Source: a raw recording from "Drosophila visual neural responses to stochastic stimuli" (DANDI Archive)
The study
The authors alter ion channel expression in single cell types of the fly's motion-detection circuit and ask how input timing bears on speed tuning. T4 (light edges) and T5 (dark edges) are direction-selective; Mi1 is one of T4's excitatory inputs.

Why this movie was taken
It is one of many recordings, from manipulated and control flies, of T4/T5 responses to visual stimuli including random gratings. This living female overexpresses the potassium channel slowpoke in Mi1. T4 and T5 carry GCaMP6f, brighter when calcium rises; two-photon imaging of the optic lobe, 930 nm excitation. Left: fluorescence, fixed contrast. Right: dF/F against each pixel's 25th percentile in this clip, -100% (black) to +705.6% (white). Clip 0 to 59.69 s, 195 frames, each averaging 4 raw frames (raw frames 1-780 of 12762; 13 Hz assumed), so fast changes are blurred. Stimulus times and scale are not stored; orientation may be changed. Frames appear already motion-corrected; 213 raw frames shifted by over 8 px were moved back, leaving black margins and possible jumps, so dF/F near the edges may be unreliable. Stripes or uniform flicker are probably stray stimulus light.

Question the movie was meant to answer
How do T4 and T5 respond to visual stimuli when Mi1 overexpresses slowpoke?

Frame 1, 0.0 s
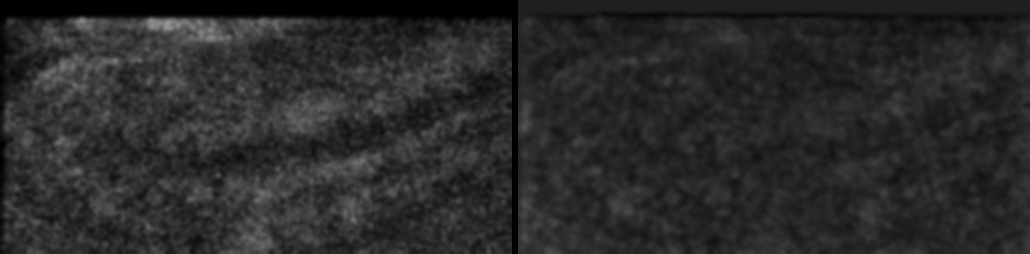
T4 and T5 neurons compute the direction of visual motion in the fly's optic lobe. T4 dendrites in the medulla compare signals from neighbouring columns, with Mi1 supplying fast excitation when light increases; T5 does the same for dark edges in the lobula, using other inputs. Both send axons to the lobula plate, where, from other work, four subtypes tuned to four directions end in four stacked layers. Slowpoke is a calcium-activated potassium channel, so extra copies in Mi1 probably repolarise it sooner and shorten or weaken its drive onto T4. That could shift T4's speed tuning, while T5, which lacks direct Mi1 input, should be less affected. GCaMP6f sits in T4 and T5, so Mi1's altered activity can be judged only through them.

The T4/T5 population now appears near its resting calcium level: dF/F is low and almost even, with only grain-like fluctuations. Resting GCaMP6f faintly outlines oblique bands of labelled processes split by a darker strip, probably neuropil layers or neighbouring neuropils separated by sparsely labelled tissue, though T4 and T5 cannot be told apart here. No group of processes stands out as responding, and without stimulus times this quiet could mean no motion on the screen or motion that these cells do not prefer.

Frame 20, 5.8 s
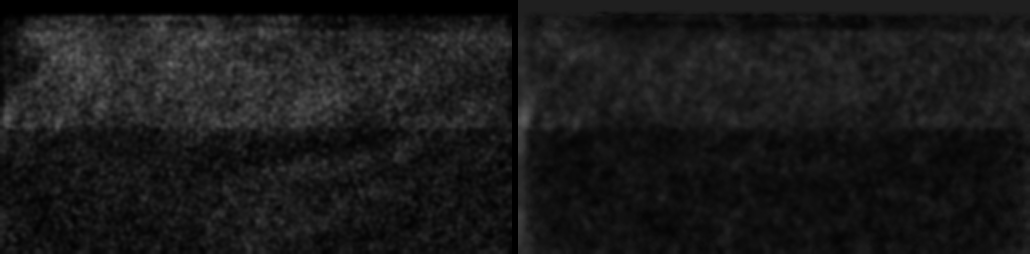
T4 and T5 probably stayed near resting calcium throughout these six seconds, with no sustained layer-wide response to motion. From 0.9 to 1.5 s a band of processes beside the dark strip rose in dF/F, but the tissue was displaced in those frames, and the rise was gone by 1.8 s. Labelled neuropil sliding over pixels that usually sample the sparse strip would give the same result, so I would not call it a motion response. Two compact bright spots each lasted well under a second. The one at 0.9 to 1.5 s is probably a labelled structure that sits at the field border at rest and was carried into view by the displacement. The other, near a field corner from about 2.2 to 3.1 s, has no such resting counterpart; it may be carried in by movement too, although a brief local calcium rise cannot be excluded.

Now signal drops to about half across all tissue beyond one straight scan-line boundary, ignoring the oblique bands. Calcium loss in separate neurons would not follow such an edge; averaging realigned raw frames whose lower part is blank explains it. Mi1's slowpoke effect therefore remains untested here.

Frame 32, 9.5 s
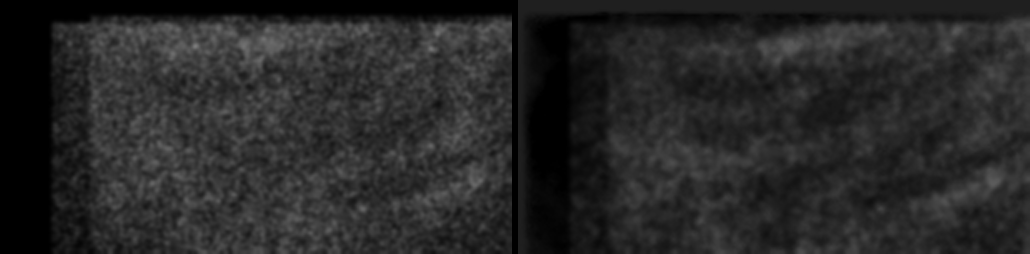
The brain is probably moving within the head, perhaps as the fly struggles or its head muscles contract, and this makes any T4/T5 response hard to read. From about 7 s the labelled neuropil is displaced by large amounts whose direction changes from frame to frame, although realignment errors could add to this. Curved bands rise in dF/F beside the dark strip at 7.1 s, but bands and patches appear elsewhere at 8.9 and 9.5 s. The early bands shift with the tissue, so labelled processes sliding over normally dim pixels are the simpler explanation for them.

The patches at 8.9 and 9.5 s are more open. In five other flies of this dataset, two with the same manipulation and three labelled as driver controls, T4/T5 activity rises between about 8.5 and 10.5 s. The recordings probably share a stimulus sequence, so a visual response may lie under the displacement here too. Nothing in these frames separates it from motion or shows what slowpoke in Mi1 does.

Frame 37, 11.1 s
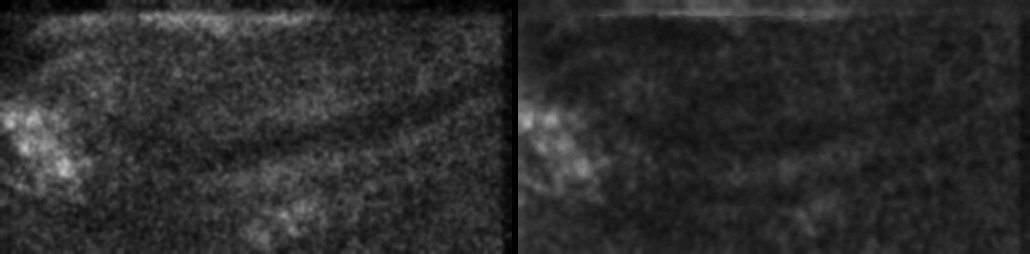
T4/T5 processes at one end of the labelled band probably become active as a moving stimulus starts across the fly's view, while the brain is still settling. By 11.1 s the oblique bands and dark strip are back near their resting places, and a lumpy cluster of processes lights up at one border of the field, where nothing similar lay at rest. In five other flies of this dataset, driver controls included, a front of activity starts across the same view from the same end at about 11 to 12 s. A shared stimulus exciting these cells therefore explains the cluster better than a chance shift in depth, although this border was hidden in blank margin just before.

Earlier changes are less clear. Between 9.8 and 10.8 s, labelled processes along another border brighten, fade and brighten again within a third of a second each way, while the whole tissue pattern changes, so displacement explains those better. A smaller patch beyond the dark strip has lasted since 10.5 s. The bands themselves stay dim in dF/F.

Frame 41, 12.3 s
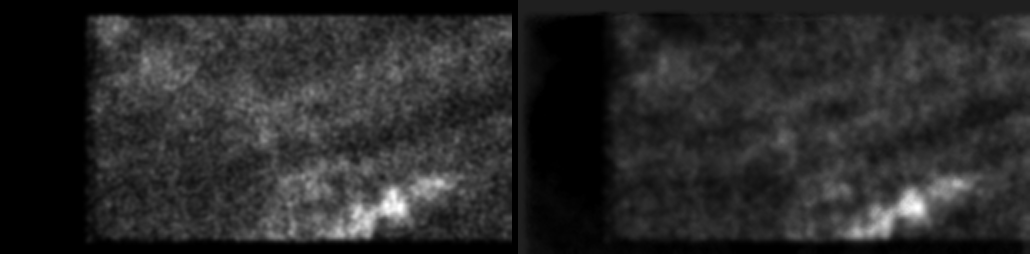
T4/T5 activity probably travels along the band, from the border where the lumpy cluster appeared toward the far side of the field. By 11.4 s the cluster has moved on and changed shape while the dark strip stays nearly in place. By 11.7 s brightness spreads along the outer part of the band, by 12.0 s a chain of lumps is lit near its middle, and by 12.3 s a coarse chain of processes or terminals well past the middle is very bright. T4/T5 terminals are arranged retinotopically, so an edge or bar moving across the eye would recruit them in this order. In five other flies the front crosses the same view, in the same direction, between about 11 and 14 s.

The front runs well away from the dark strip, in the outer part of the band, so it may follow one layer. The tissue is still shifting in several of these frames, and the modest rise of bands on both sides of the strip at 11.7 s could be a change of plane. Mi1's slowpoke effect cannot be read from a single sweep.

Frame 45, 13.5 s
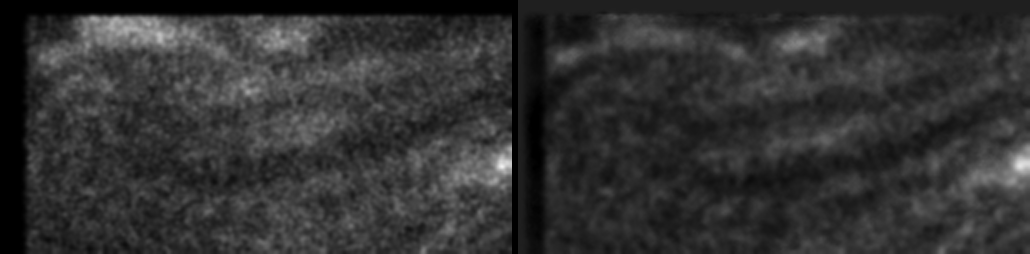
The front of T4/T5 activity probably completes its crossing and reaches the far border of the field. At 12.6 s the chain's central lump is nearly in place, while its trailing end dims and the end toward that border brightens. By 12.9 s most of the chain has faded, by 13.2 s only a patch at the border remains, and at 13.5 s that patch is bright again. The whole crossing takes roughly two and a half seconds. Recruitment and release in order, with each stretch fading over several tenths of a second, is what GCaMP6f would report if a moving edge swept over retinotopic terminals.

Throughout, the active processes lie in the part of the band farther from the dark strip, so probably in one layer of direction-selective terminals. The curved band and separate patch that appear along another border by 13.5 s are less easily tied to the sweep, and displacement of the tissue may add them. T4 and T5 cannot be told apart here, so the sweep does not isolate T4's response to altered Mi1 input.

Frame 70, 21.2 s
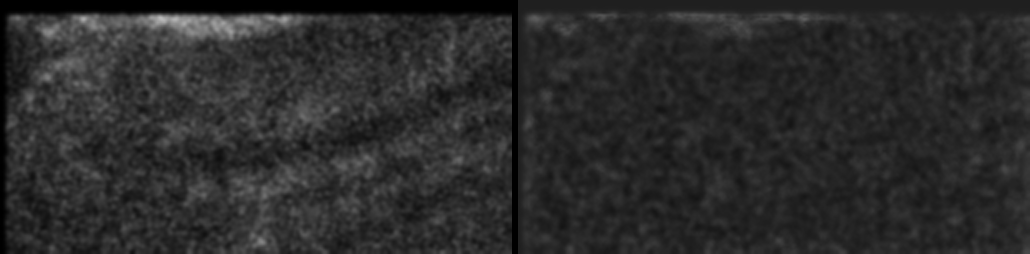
T4 and T5 return to low calcium after the sweep, and the population shows no clear response for the next six to seven seconds. By 14.8 s the labelled bands and dark strip are back near their resting positions, and the bright patches seen at 13.5 s are gone. From then to 21.2 s the bands keep their shape and dF/F stays low and grainy.

The coarse labelled processes along one border stay bright in fluorescence with little dF/F, so they are probably strongly labelled rather than newly active. The thin dF/F line at their edge varies with the blank margin and is not calcium.

Five other flies also show no sweep across the field at this time, though some have local activity. The quiet therefore more likely reflects what was on the screen than a failure of these cells: no motion, or motion that terminals in this plane do not prefer. Steady activity could also be absorbed into the baseline, so the quiet cannot be credited to slowpoke in Mi1.

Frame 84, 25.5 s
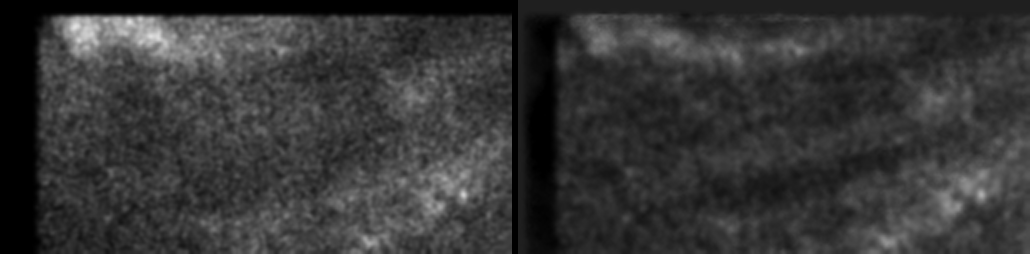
A second sweep of T4/T5 activity probably crosses the field, following the same outer path and direction as the first. At 23.4 s nested curved processes brighten at the end where the first sweep began. At 24.0 s lumps appear beyond the dark strip, and by 24.3 s they are a bright cluster near the band's middle. The bright stretch then lies progressively farther along at 24.6, 24.9 and 25.2 s, and by 25.5 s it is close to the far side. The stretch left behind dims each time, as when retinotopic terminals are recruited and released by a moving edge.

Five other flies, driver controls included, show activity crossing the same way at about 23 to 26 s, though weakly in one. That makes a shared stimulus a better explanation than structures drifting through the plane. The tissue is displaced in several frames, so some changes of shape may still come from movement. The sweep again runs far from the strip, as the first did, which suggests the same layer. It cannot say how slowpoke in Mi1 alters T4.

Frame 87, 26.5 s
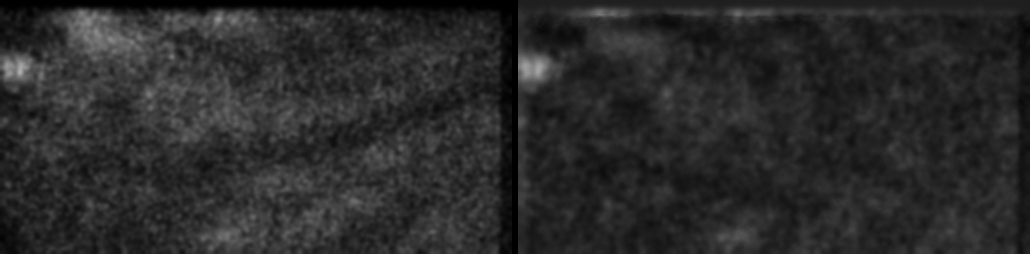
The second sweep of T4/T5 activity probably ends as its front reaches the far side of the field, and the bands return to low calcium signal. The bright chain beyond the dark strip has gone by 25.8 s. In its place, narrow bands near the far border rise modestly in dF/F and flatten by 26.2 s. These could be the last terminals to be recruited. However, the strip is still displaced in that frame and curved arcs appear at the opposite corner of the tissue, so a passing change of plane may contribute.

By 26.5 s the strip has hardly moved, yet a compact structure has become bright at the border where the sweep began. A cell body, a thick neurite or an active group of terminals could look like this. It appears after the front has passed, off the sweep path, and the tissue around it darkens at the same time. A local tilt bringing a strongly labelled structure into focus is therefore likelier, though a calcium rise is possible. The effect of altered Mi1 drive onto T4 remains unmeasured.

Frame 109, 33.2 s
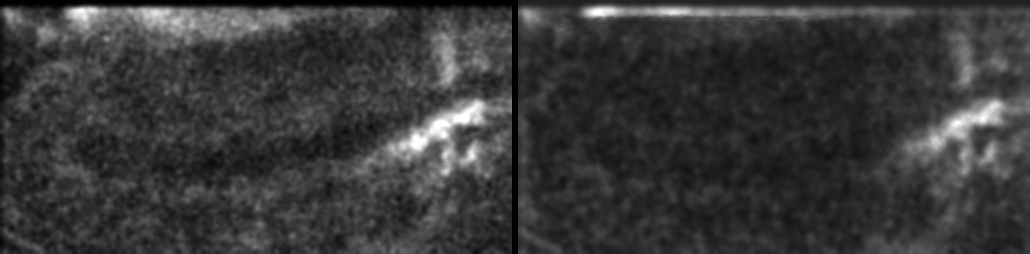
T4/T5 processes on both sides of the dark strip become active again, now starting from the end of the field where the earlier sweeps finished. The bands stay quiet from 27.7 s until at least 31.1 s. At 32.0 s a lumpy patch brightens well beyond the strip, in the outer part of the band that carried the earlier sweeps. By 33.2 s a chain lights up much closer to the strip, along the band's edge, with short branches near the earlier patch. A process across the strip brightens too, at about the same level along it.

The strip and the coarse border processes stay nearly in place, so GCaMP6f is probably reporting calcium rather than sliding tissue. Five other flies become active at the same end of the view at about 32 to 33 s, as expected of a shared stimulus. A stimulus entering the view from this side would first reach these retinotopic processes. The shift to the inner edge suggests that another layer, perhaps with a different preferred direction, has been recruited. It does not show what slowpoke in Mi1 does.

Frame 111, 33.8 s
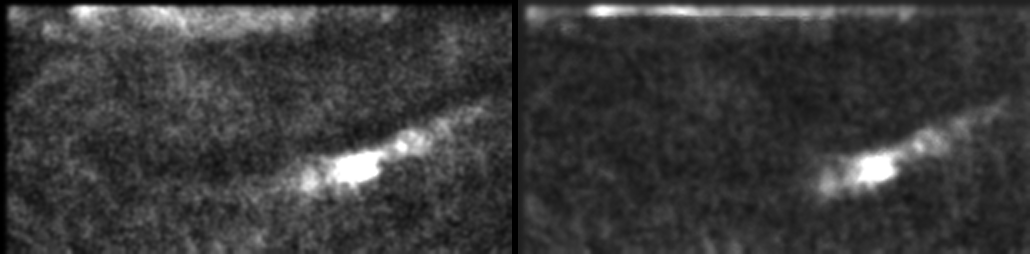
A rise in T4/T5 calcium travels along the edge of the labelled band, from the field border inward and so against the direction of the two earlier sweeps. At 33.2 s the border end of the chain is brightest. By 33.5 s an inner lump has lit up where the tissue had been dim. By 33.8 s it is very bright in nearly the same place, about four to five times above baseline, while a new patch starts beyond it and the border end fades.

A moving edge sweeping over retinotopic terminals would recruit and release them in this order. The dark strip and coarse border processes barely shift, and five other flies show activity crossing the same way at this time, including two recordings with no large frame shifts. A tilting brain would not do that in every fly.

The active processes lie less than half as far from the strip as those in the earlier, opposite sweeps. That is what lobula plate layers with opposite preferred directions would show. If these are T4 terminals, altered Mi1 has not silenced them, but T5 would look the same.

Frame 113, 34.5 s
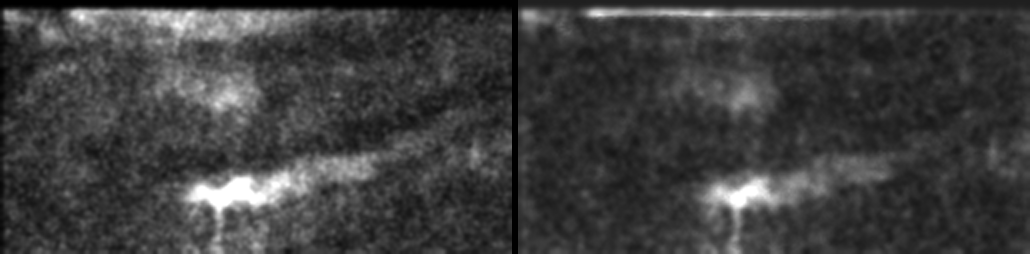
T4/T5 activity probably keeps sweeping inward along the band, and a moving edge now explains this better than tilt. At 34.2 s the lump that peaked at 33.8 s is still in place but dimmer, while the patch ahead of it strengthens. By 34.5 s that next stretch is the brightest, with a fading trail behind it, as expected if retinotopic terminals switch on in turn and GCaMP6f decays over several tenths of a second. The dark strip stays nearly still.

Across the strip, a broader patch emerges at 34.2 s and strengthens, roughly level with the front. It may be another layer or neuropil representing the same part of visual space. A thin process joined to the brightest stretch has also lit up, running away from the strip; it is probably a T4/T5 axon or neurite carrying calcium. Tilt could still have brought either into view. T4 and T5 remain indistinguishable, so slowpoke's effect through Mi1 is still unmeasured.

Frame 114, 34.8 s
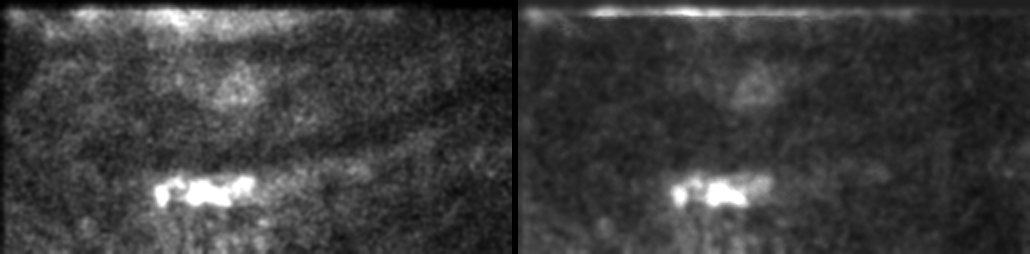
T4/T5 activity advances one more step along the band. A separate lump lights up ahead of the earlier front, and the stretch behind it dims to a faint trace. The bright part is now broken into distinct lumps, which could be terminals of neighbouring visual columns recruited in turn. The dark strip still holds its place, so the tissue has not simply slid along.

The thin process, bright 0.3 s ago, is gone and fainter streaks lie near its place; calcium in a neurite could fall that fast, but a small plane change would also do it. The patch across the strip becomes a loose ring without advancing in this step. Over the whole sweep, however, activity across the strip has also run inward, beginning near the border and reaching this level by about 34.5 s. It probably belongs to a second retinotopic neuropil, perhaps dendrites of T4 or T5, viewing the same part of space. The ring itself may be a cell body with a dim nucleus or a cluster of processes. None of this shows what slowpoke in Mi1 does.

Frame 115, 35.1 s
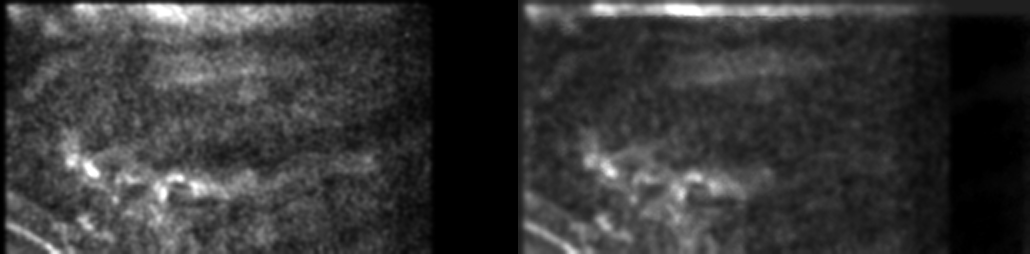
T4/T5 activity reaches still farther along the band, with new lumps lighting up well ahead of the old front. The large bright stretch behind them shrinks to a thin chain, and the separate lump at the former front and the small arch beside it keep their places but dim sharply. Fixed processes that rise and fall in turn fit retinotopic terminals released behind a moving edge, and the fall is similar to that seen at earlier points of the sweep.

A wide blank margin appears on the far side, but the dark strip and the dimming lumps stay where they were, so this realignment does not show that the brain moved. The margin only hides the part of the band where the sweep began. Finer processes also appear on several sides, a curved line lights up at the corner ahead of the front, and the ring across the strip gives way to a broad streak. The curved line could be neurites joined to newly active terminals or a slight change of plane. The sweep itself still reads best as calcium.

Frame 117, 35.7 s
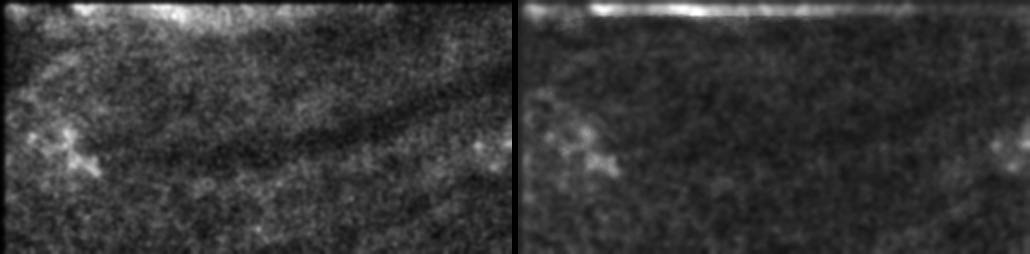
T4/T5 activity reaches the last stretch of the band and subsides there, so the front has crossed most of the field in about two and a half seconds. At 35.4 s the lumps ahead of the old front grow into a branched cluster several times brighter than baseline, while the chain behind them fades to a faint arch in its old place. By 35.7 s the cluster keeps its outline and position but is much dimmer, and the dark strip is again continuous and clear. Fixed processes that brighten and fade in turn are what a moving edge over retinotopic terminals would produce. The cluster loses more than half its signal in 0.3 s, like the terminals passed earlier, so this is probably the ordinary fall of calcium and GCaMP6f.

A fresh patch now brightens at the border where the sweep began. It lies farther from the strip, in the outer part of the band, so it is probably another layer rather than the start of a new sweep along this edge; blank margin hid its onset. Nothing here separates T4 from T5, so slowpoke's effect in Mi1 stays open.

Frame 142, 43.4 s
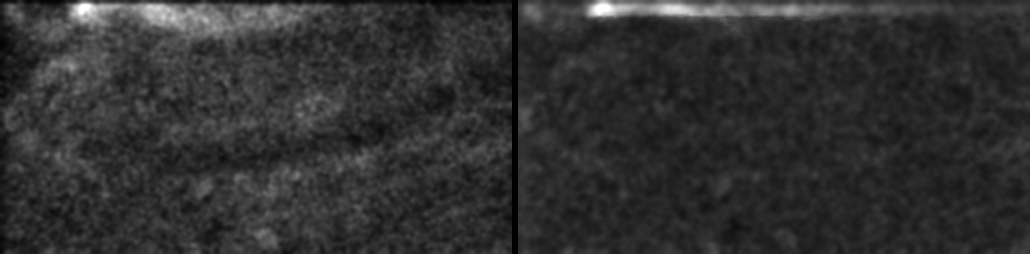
T4 and T5 return to low calcium over the next second, and the patch at the border where the sweep began leads nowhere. By 36.9 s that patch and the branched cluster are both gone. The sweep took over two seconds to cross, so another should have been under way by 36.9 or 38.2 s, yet the bands are quiet. The patch was therefore a local or late response, or a passing change of plane.

A curved process near the end of the sweep path is then bright at 39.4 s, fainter at 40.9 s and brightest at 42.2 s, when lumps extend its curve. A faint arc lay there at rest and the dark strip barely moves, so T4/T5 calcium may have risen in a curved layer. Blank margin at 42.2 s and two rounded structures emerging across the strip by 43.4 s, as the arc fades, make a slow depth change at least as likely. With no stimulus record, neither the quiet nor the arc can be tied to slowpoke in Mi1.

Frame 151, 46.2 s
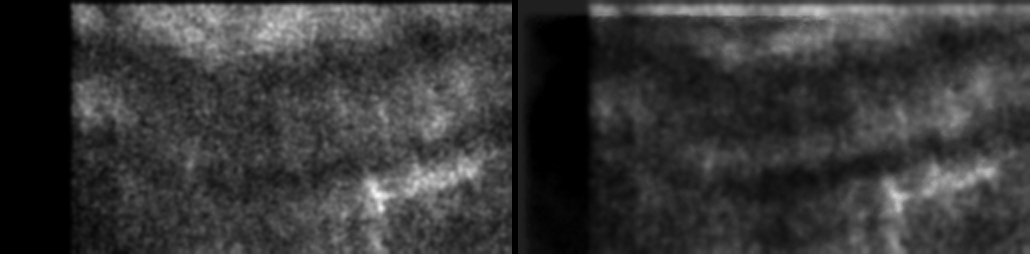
T4/T5 calcium probably rises again at the border where the last sweep began, as the tissue is displaced once more. Until 45.2 s the bands stay mostly quiet. One short process near the opposite border is bright at 44.3 s, faint at 44.9 and 45.2 s, and bright again with extra lumps at 45.5 s, which suits a shifting plane better than GCaMP6f.

At 45.5 s a chain lights up along the band's edge while the dark strip is only slightly displaced, as at 33.2 s. By 46.2 s it is a strong chain with a side branch, brighter than this stretch of band at rest, so sideways sliding alone cannot make it. Five other flies become active at this end of the view at about 45 to 46 s, so a shared visual stimulus is the likely cause. The broad band across the strip rises partly where the displaced strip used to lie, but it appears at the same level along the band and may include a real response in a second neuropil. Slowpoke's effect in Mi1 stays unmeasured.

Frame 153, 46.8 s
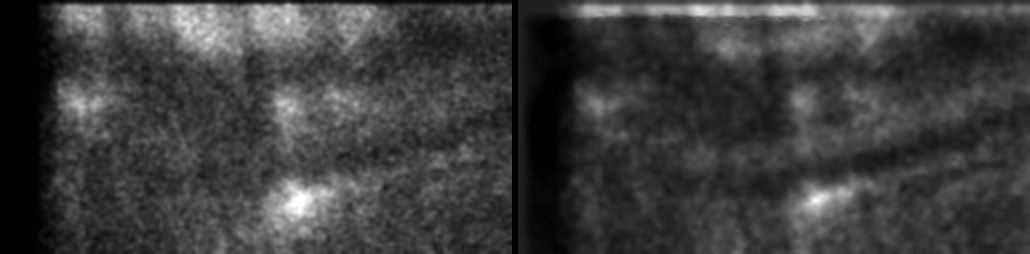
T4/T5 activity sweeps inward along the band's edge again. The branched lump that led the chain dims by 46.5 s, as a lobed cluster lights up farther inward; by 46.8 s the inner part of that cluster is the brightest, and the chain behind it has faded to a weak trail. The dark strip shifts much less than the front, so sideways sliding cannot produce this. Successive recruitment and release of retinotopic processes by a moving edge would, and five other flies show activity moving the same way at this time. Measured from the displaced strip, the front lies in the same inner layer as the sweep at 33 to 35 s.

Across the strip, the broad band fades while a patch appears farther inward, roughly level with the front. The same ordered movement occurs across the strip in other flies, so two neuropils viewing the same part of space is now the better explanation. The lost branches and the reshaped border processes suggest that some displacement is added. Slowpoke's effect through Mi1 stays unmeasured without stimulus speed or a matched control.

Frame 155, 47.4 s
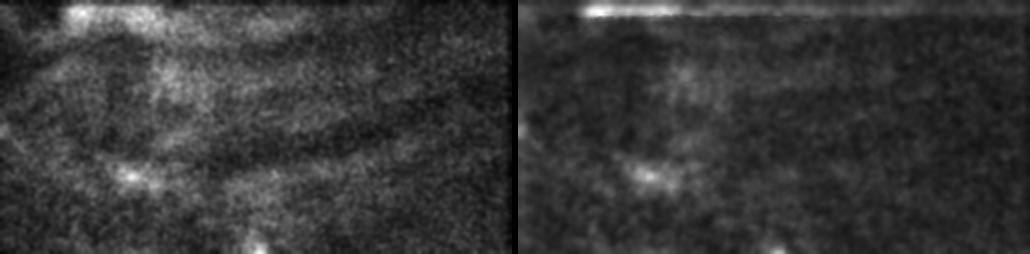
T4/T5 activity completes most of another inward sweep as the tissue returns toward its resting position. At 47.1 s the cluster that led at 46.8 s dims close to where it lay, while a weak chain appears ahead of it. By 47.4 s a compact cluster near the chain's inner end is the brightest part of the band, and the old front is almost gone. The dark strip holds roughly its course, so retinotopic processes activated in turn by a moving edge still fit. From 45.5 s the crossing has taken about two seconds, close to the pace of the sweep at 33 to 35 s.

The front weakens at 47.1 s before brightening again, and the patch across the strip nearly vanishes, probably because the displaced tissue is blurred in that frame. By 47.4 s a broad patch lies roughly level with the front again, which supports two neuropils seeing the same place. A compact spot at another border, off the sweep path, could be a strongly labelled process entering the plane, since a fainter one sits there at rest. T4's response to altered Mi1 cannot be isolated.

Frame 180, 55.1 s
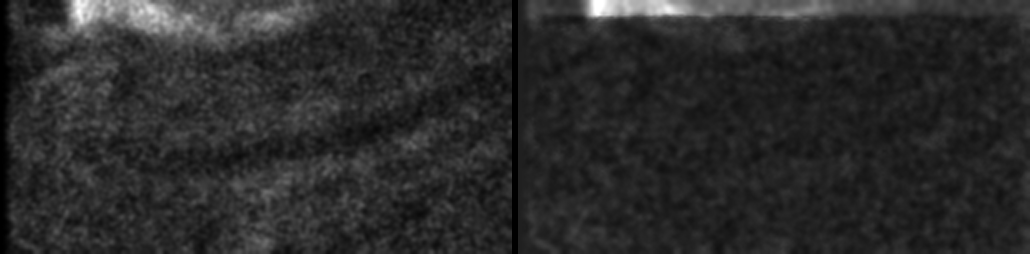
T4 and T5 return to low calcium as the sweep ends at about the place it had reached by 47.4 s. The compact cluster is already dim by 47.7 s, brightens weakly again near the same place at 48.9 s together with a small patch across the strip, and is gone by 49.8 s. The brief return could be a little late activity or a small plane change, since both places flicker together. No new front appears farther inward.

The band's edge then gains modest dF/F at 51.1 s and more at 52.6 s, but this is probably not a layer response. A dark line runs right beside the bright one, as expected when the dark strip slides sideways and labelled band lands on its resting place. Both have gone by 53.8 s. Unlike the sweeps, this shows no local lumps recruited in turn, and none of five other flies has a sweep at this time.

By 55.1 s the tissue is quiet; the bright border dF/F follows the shifting blank margin. Slowpoke's effect through Mi1 remains unmeasured.

